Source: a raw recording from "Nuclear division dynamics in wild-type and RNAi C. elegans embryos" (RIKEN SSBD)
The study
A collection of 3D time-lapse DIC recordings of early C. elegans embryos, either wild type (N2) or with one gene silenced by RNAi, made to measure nuclear division dynamics. This is one recording of many, not chosen for what it shows, and may be uneventful.

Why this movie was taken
It records one embryo after RNAi of rpb-8 (F26F4.11), a gene whose name denotes an RNA polymerase subunit. The copy at hand includes three recordings of this RNAi and four of wild type. Imaging is label-free DIC: there is no fluorescent marker, and grey levels reflect optical gradients in the specimen. The six panels are six focal planes of the same embryo, 3.5 µm apart, in reading order (three above, three below), so a nucleus can pass from one panel to the next. Scale 0.158 µm per pixel. 180 frames, 40 s apart, 0 to 119.3 min; time since fertilisation is not recorded. Anterior is not marked. Each frame was shrunk and divided by its median brightness, so overall brightness changes cannot be judged. Eleven frames are missing and black; these are not events. How and when RNAi was applied is not stated.

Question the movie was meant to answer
When and where do nuclei divide in this embryo over the recording, and does this differ from wild type?

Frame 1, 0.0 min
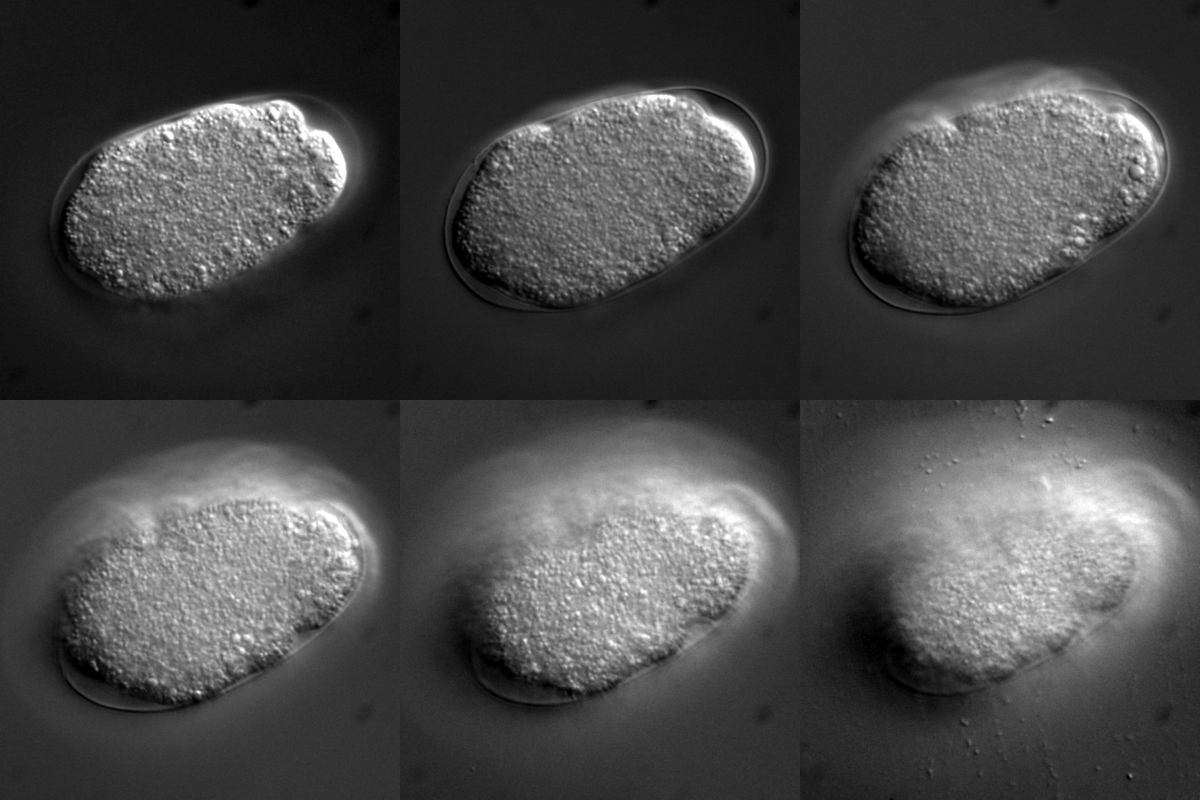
This is a single C. elegans zygote inside its eggshell, its cytoplasm packed with yolk and lipid granules that give the rough DIC texture. Nuclei exclude these granules, so they normally appear as smooth discs and vanish when the envelope breaks down at mitosis. In wild-type embryos, actomyosin contractions ruffle the cortex after meiosis. The sperm centrosome then helps polarise it, the pronuclei meet, and the spindle shifts rearward, producing a larger anterior AB and a smaller posterior P1, which divide asynchronously.

RPB-8 is, by homology, a subunit shared by RNA polymerases I, II and III. The first divisions run mainly on maternal products, and zygotic transcription starts at around the four-cell stage. Its loss might therefore disturb later cycles more than the first, unless depletion had already harmed the oocyte. The recording tests this through division timing and position.

The embryo is now uncleaved: no membrane crosses the granular cytoplasm in any plane, and no nucleus or spindle is clear. Its cortex is indented, with a deep notch near one end and a shallower one along a side, as expected of contractile ruffling before pronuclear meeting. The more deeply notched end is probably anterior, but the pronuclei must confirm that.

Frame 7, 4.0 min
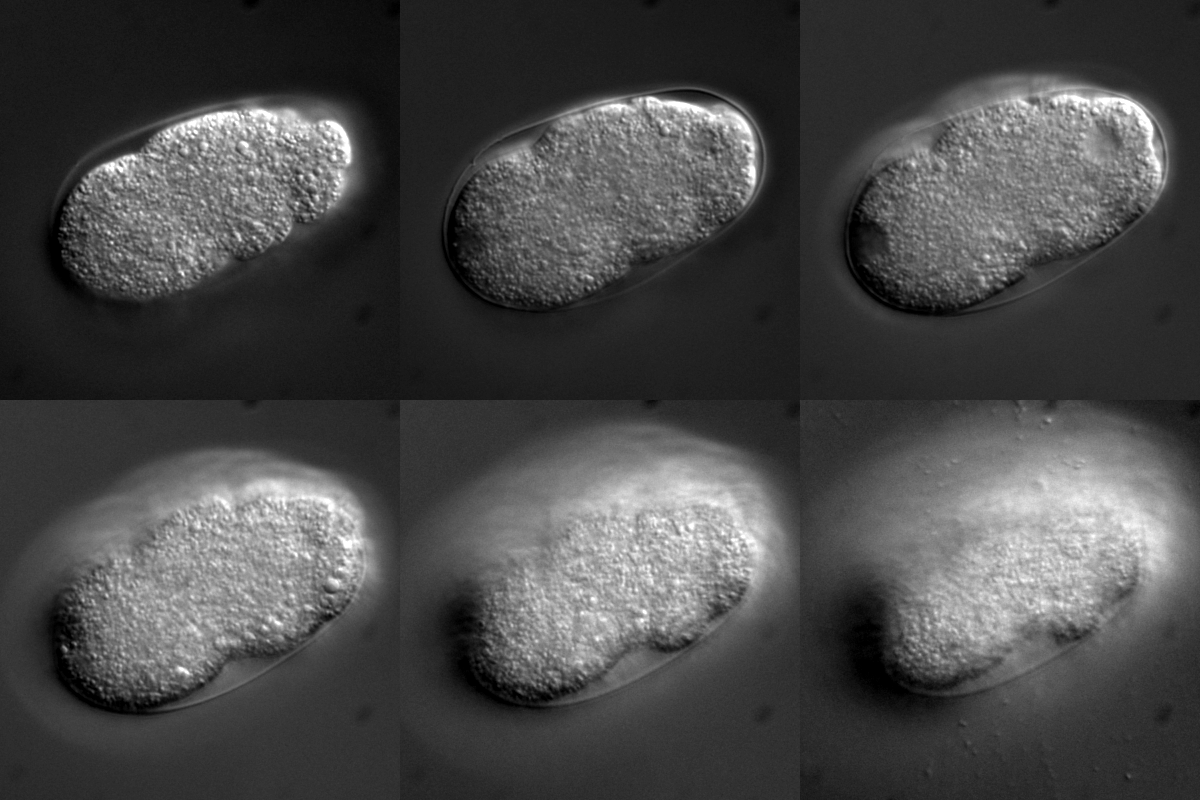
The zygote has begun to polarise and form a pseudocleavage furrow. The indentations seen at the start shift and partly relax, then from about 2 min a notch on one flank deepens and a shallower one faces it, pinching the waist by 4.0 min. No spindle or complete membrane is visible, so this is not cytokinesis.

One end rounds up, stays smooth and fills its end of the eggshell, while the other keeps folding into lobes. In wild type, the sperm centrosome lowers RhoA-driven actomyosin contractility nearby, and cortical flow carries myosin and anterior PAR proteins away; the furrow forms near the border of the contractile anterior. That probably happens here.

A smooth patch lies against the quiet end from about 2–2.7 min, probably the sperm pronucleus, and a granule-free disc is clear near the ruffled end by 4.0 min, probably the oocyte pronucleus. This supports the ruffled end as anterior. Early polarisation therefore appears to proceed despite rpb-8 RNAi.

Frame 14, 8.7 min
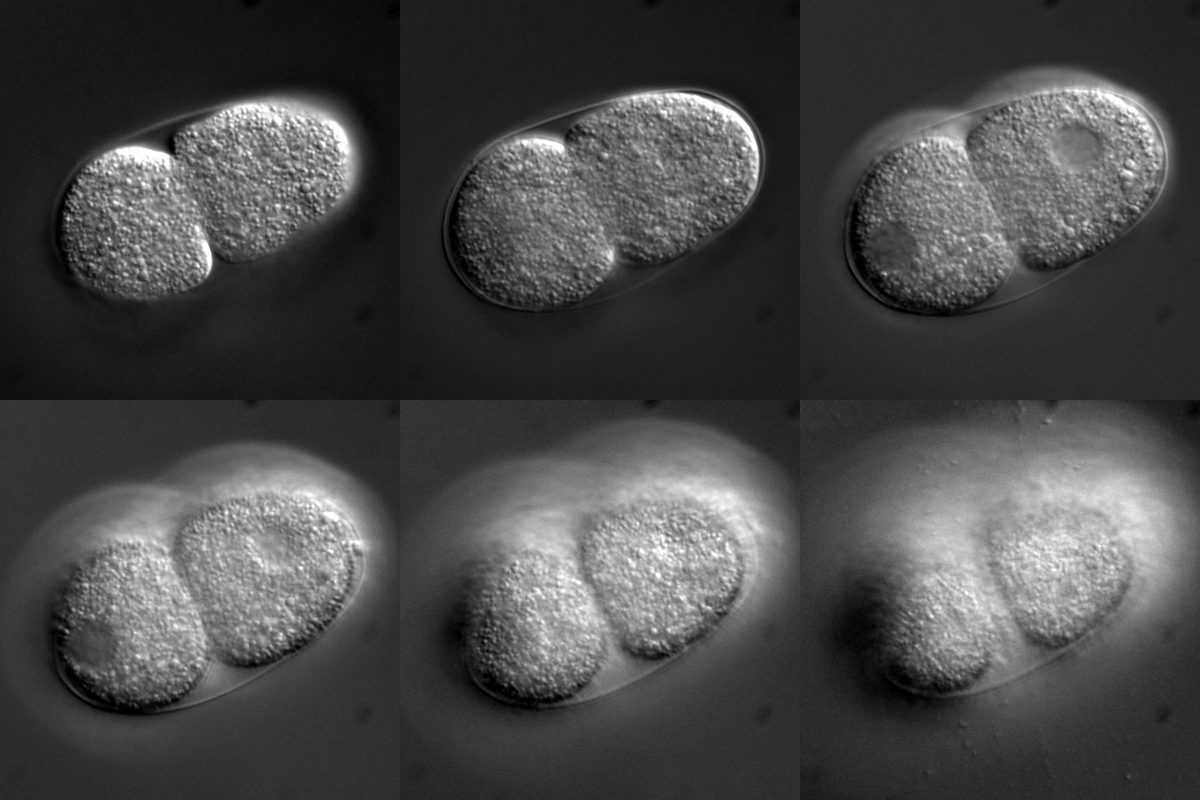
The zygote is driving its pseudocleavage furrow to an unusually deep constriction. By 5.3 min a boundary divides anterior from posterior cytoplasm in the lower planes, and by 8.7 min deep notches and a dividing line appear in most planes. Planes near the surface cut the furrow tangentially and exaggerate its depth, so complete separation is unproven. This is probably not cytokinesis: both presumed pronuclei preceded the furrow, and no spindle or nuclear envelope breakdown is visible.

The presumed oocyte pronucleus becomes a larger, sharper disc, consistent with nuclear import and chromatin decondensation, and shifts slightly inward from the anterior cortex. The presumed sperm pronucleus stays near the posterior cortex. The anterior cortex mostly smooths as the furrow deepens, so contraction probably becomes concentrated in the actomyosin ring.

Wild-type pseudocleavage is usually shallower and regresses as the pronuclei meet. Relaxation here would confirm this reading; one embryo cannot tie the depth to rpb-8 loss.

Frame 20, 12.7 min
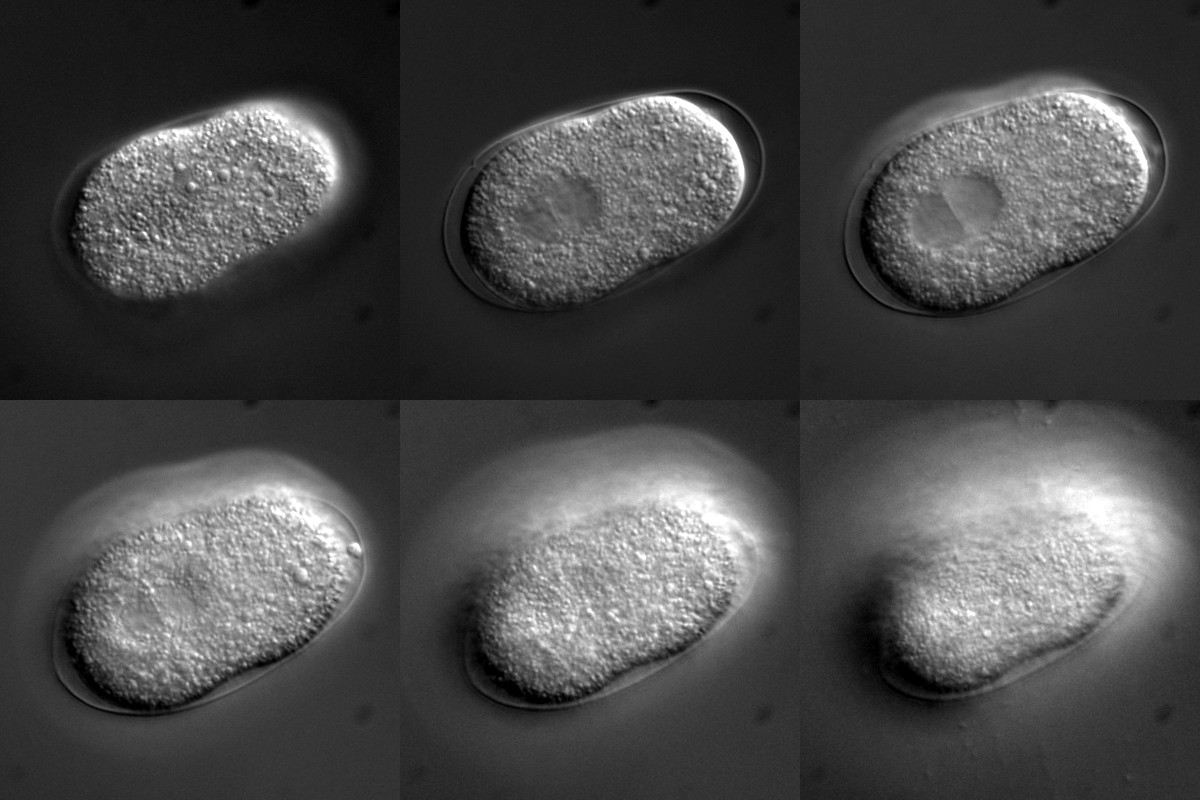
The two pronuclei have met in the posterior half, and the pseudocleavage furrow has relaxed, so this is still one cell. The oocyte pronucleus travels posteriorly, faster from about 10 min, and passes through the constricted waist at 10.7 min. This shows the waist was open and confirms that the furrow was not cytokinesis. The sperm pronucleus moves a shorter way inward, they meet by 11.3 min, and by 12.7 min they are pressed flat together with a straight interface.

In wild type, dynein draws the oocyte pronucleus along microtubules from the sperm centrosomes, probably the case here. Most of the furrow opens between 10.7 and 11.3 min, probably as cortical actomyosin tension falls. The rounded-up cell now leaves gaps at both ends of the eggshell, and a small body at the ruffled end, probably a polar body, supports that end as anterior.

Both nuclei still exclude granules, so mitosis has not visibly begun. In wild type, the joined pronuclei then centre and rotate before the spindle forms. Pronuclear migration and meeting succeed despite rpb-8 RNAi.

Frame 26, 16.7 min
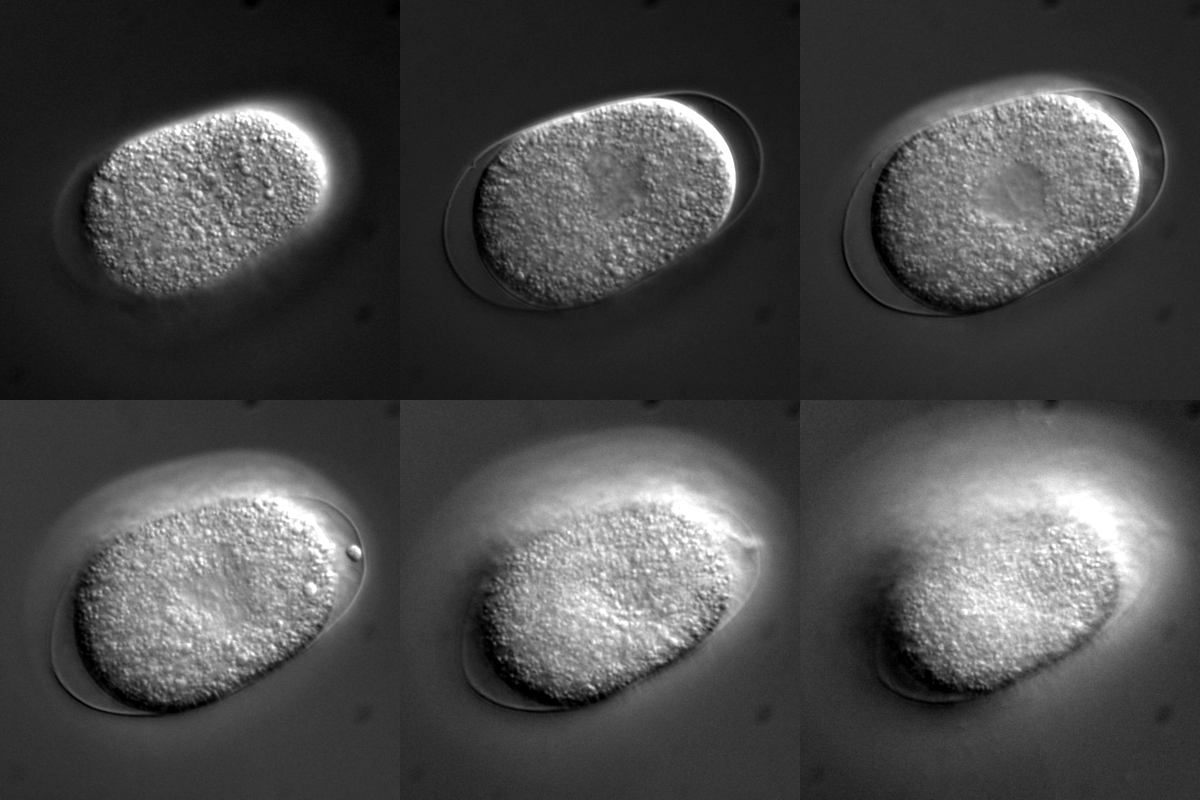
The zygote has centred its pronuclei and is entering its first mitosis. The joined pair moves forward from the posterior half, mostly by 14.0 min, and sits at or slightly anterior to mid-cell by 14.7 min, with both discs and their interface still clear. By 16.0 min the discs are smaller with softer rims, and the clearing shrinks further by 16.7 min, so the envelopes probably begin to leak between 14.7 and 16.0 min. The interface between them remains visible at 16.7 min, so breakdown is not yet complete. In wild type, lamina and pores are lost first near the centrosomes, and membranes between the two pronuclei persist until just before anaphase (PMC8956289).

In wild type, dynein pulling on astral microtubules centres the pair and rotates it so the centrosomes lie along the long axis. Here the interface still runs roughly across the cell at 16.7 min, so that rotation is not evident even as the envelopes open. It may finish later, or the axis may be tilted through the planes.

The last waist indentation disappears and the cell shortens, widening the posterior gap inside the eggshell. Mitotic entry proceeds despite rpb-8 RNAi.

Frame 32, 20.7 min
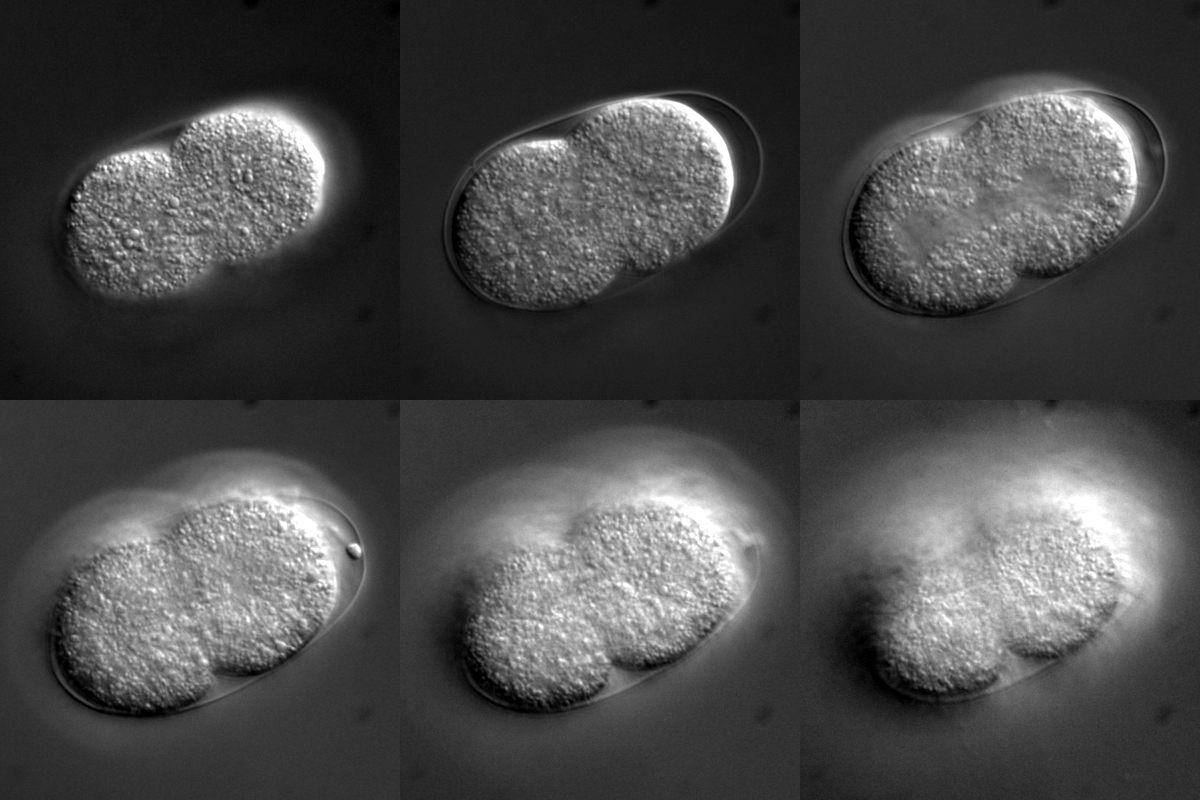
The zygote has swung its first spindle into line and is now dividing. The interface between the pronuclei fades by 18.0 min, as the clearing becomes an elongated band lying obliquely, roughly 35–40° off the long axis. The band turns to about 17° by 18.7 min and lies along the axis by 19.3 min, so the rotation missing earlier happens late, in the assembled or assembling spindle. In three wild-type embryos from the same set, the band was already within about 12° of the axis as it elongated. By 20.7 min it ends in two separated clearings, one in each half, indicating anaphase. In wild type, cortical dynein pulls the asters and their chromosomes apart, probably the case here.

A waist indentation appears at 20.0 min and deepens from both flanks within 40 s. Because it follows spindle elongation, this is true cytokinesis, probably a RhoA-driven actomyosin ring; the mid-plane still shows a broad bridge. As the ring squeezes, the cell lengthens and fills most of the posterior gap.

The furrow lies close to mid-cell, so the expected larger AB is not yet obvious. Furrowing starts roughly 4–5 min after the pronuclear rims first soften, so the first mitosis shows no clear delay with rpb-8 RNAi.

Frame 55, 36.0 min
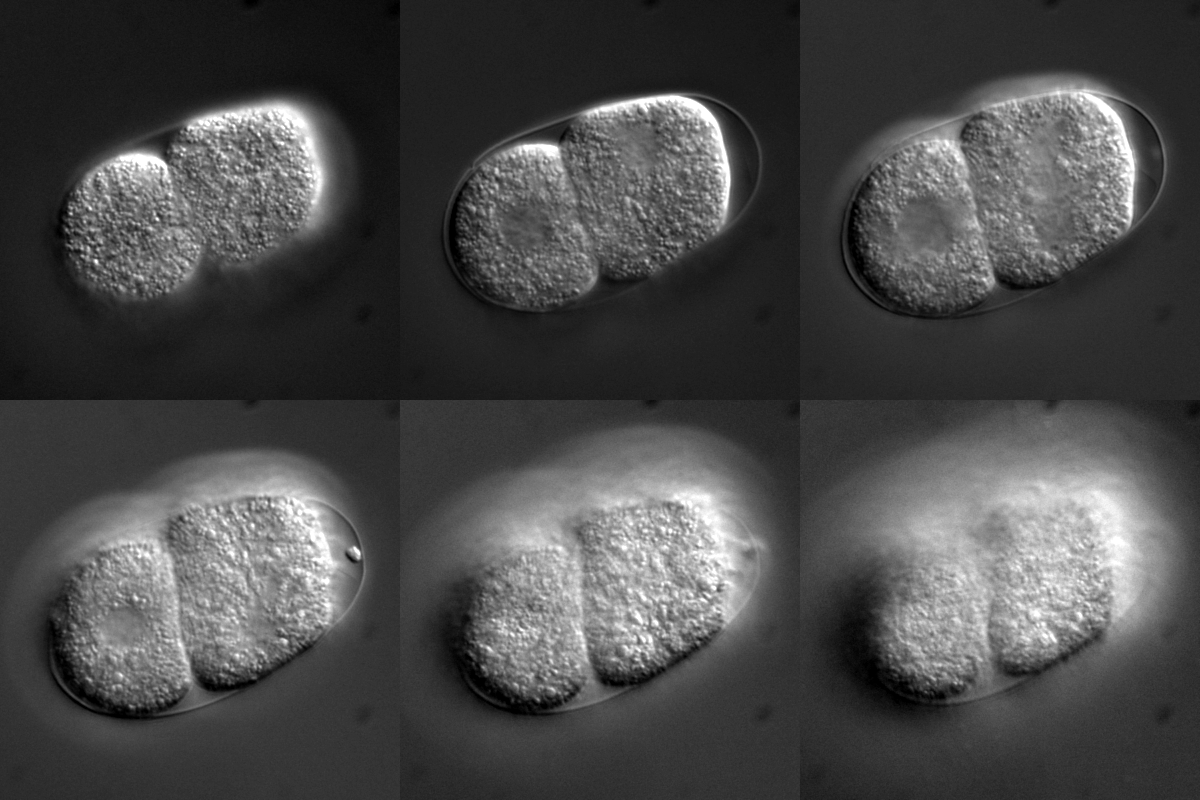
The embryo has completed an unequal first cleavage, and its daughters are cycling asynchronously. A membrane separates larger AB, on the polar-body side, from smaller P1 by 23.3 min, settling the size question left at furrowing. This fits PAR-dependent posterior spindle displacement. Nuclei re-form and enlarge into clear discs by 30.7 min, as AB rounds and bulges into P1.

AB leads: its disc loses its outline by 33.3 min, probably nuclear envelope breakdown. By 36.0 min AB is broader across the egg and has two separated clearings near opposite flanks, indicating anaphase on a transverse spindle. No AB furrow is clear yet.

P1's nucleus lies toward the posterior at 30.7 min but is near the cell's centre at 36.0 min. Its blurred clearing suggests entry into mitosis, with breakdown uncertain. In wild type, P1 lags partly through lower levels of mitotic activators and checkpoint activity. AB reaches anaphase about 16 min after first furrowing, so no gross delay is evident, though temperature is unknown.

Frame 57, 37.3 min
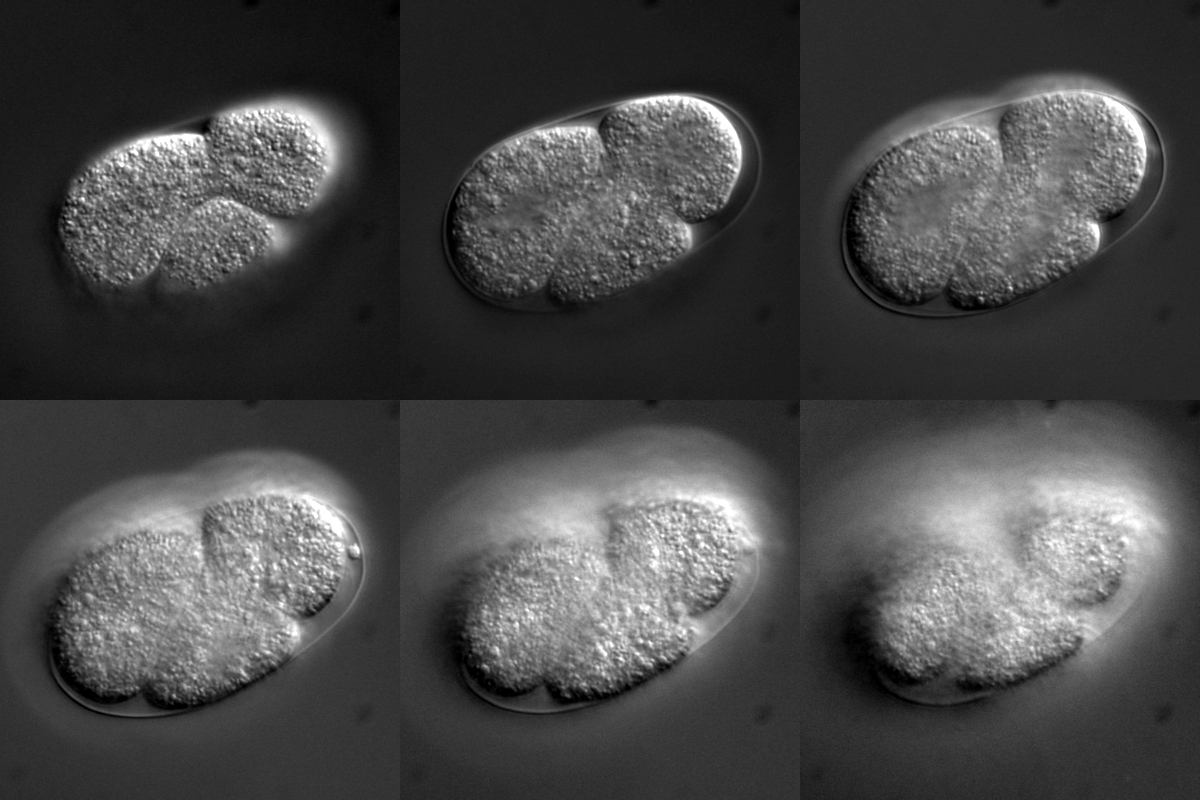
AB is now in cytokinesis, and its division is skewing to lay out the four-cell embryo. A furrow cuts in from its free anterior face: near the upper surface a boundary already separates the two daughters, while deeper planes keep a broad bridge, so cleavage is incomplete. One daughter stays at the polar-body end, and the other slides back along one flank as P1 extends forward along the opposite flank. In wild type, AB's elongating spindle is too long for the egg's width and tilts inside the shell. The rearward daughter becomes ABp and marks dorsal, so that flank is probably dorsal here. The AB–P1 boundary fades in mid-planes, probably because it now slopes through them; fusion is unlikely.

P1 has entered mitosis: its rounded clearing becomes an irregular, elongated one, roughly along the egg's long axis, probably an early spindle. It trails AB's breakdown by roughly 3–6 min, so AB-first asynchrony persists despite rpb-8 RNAi.

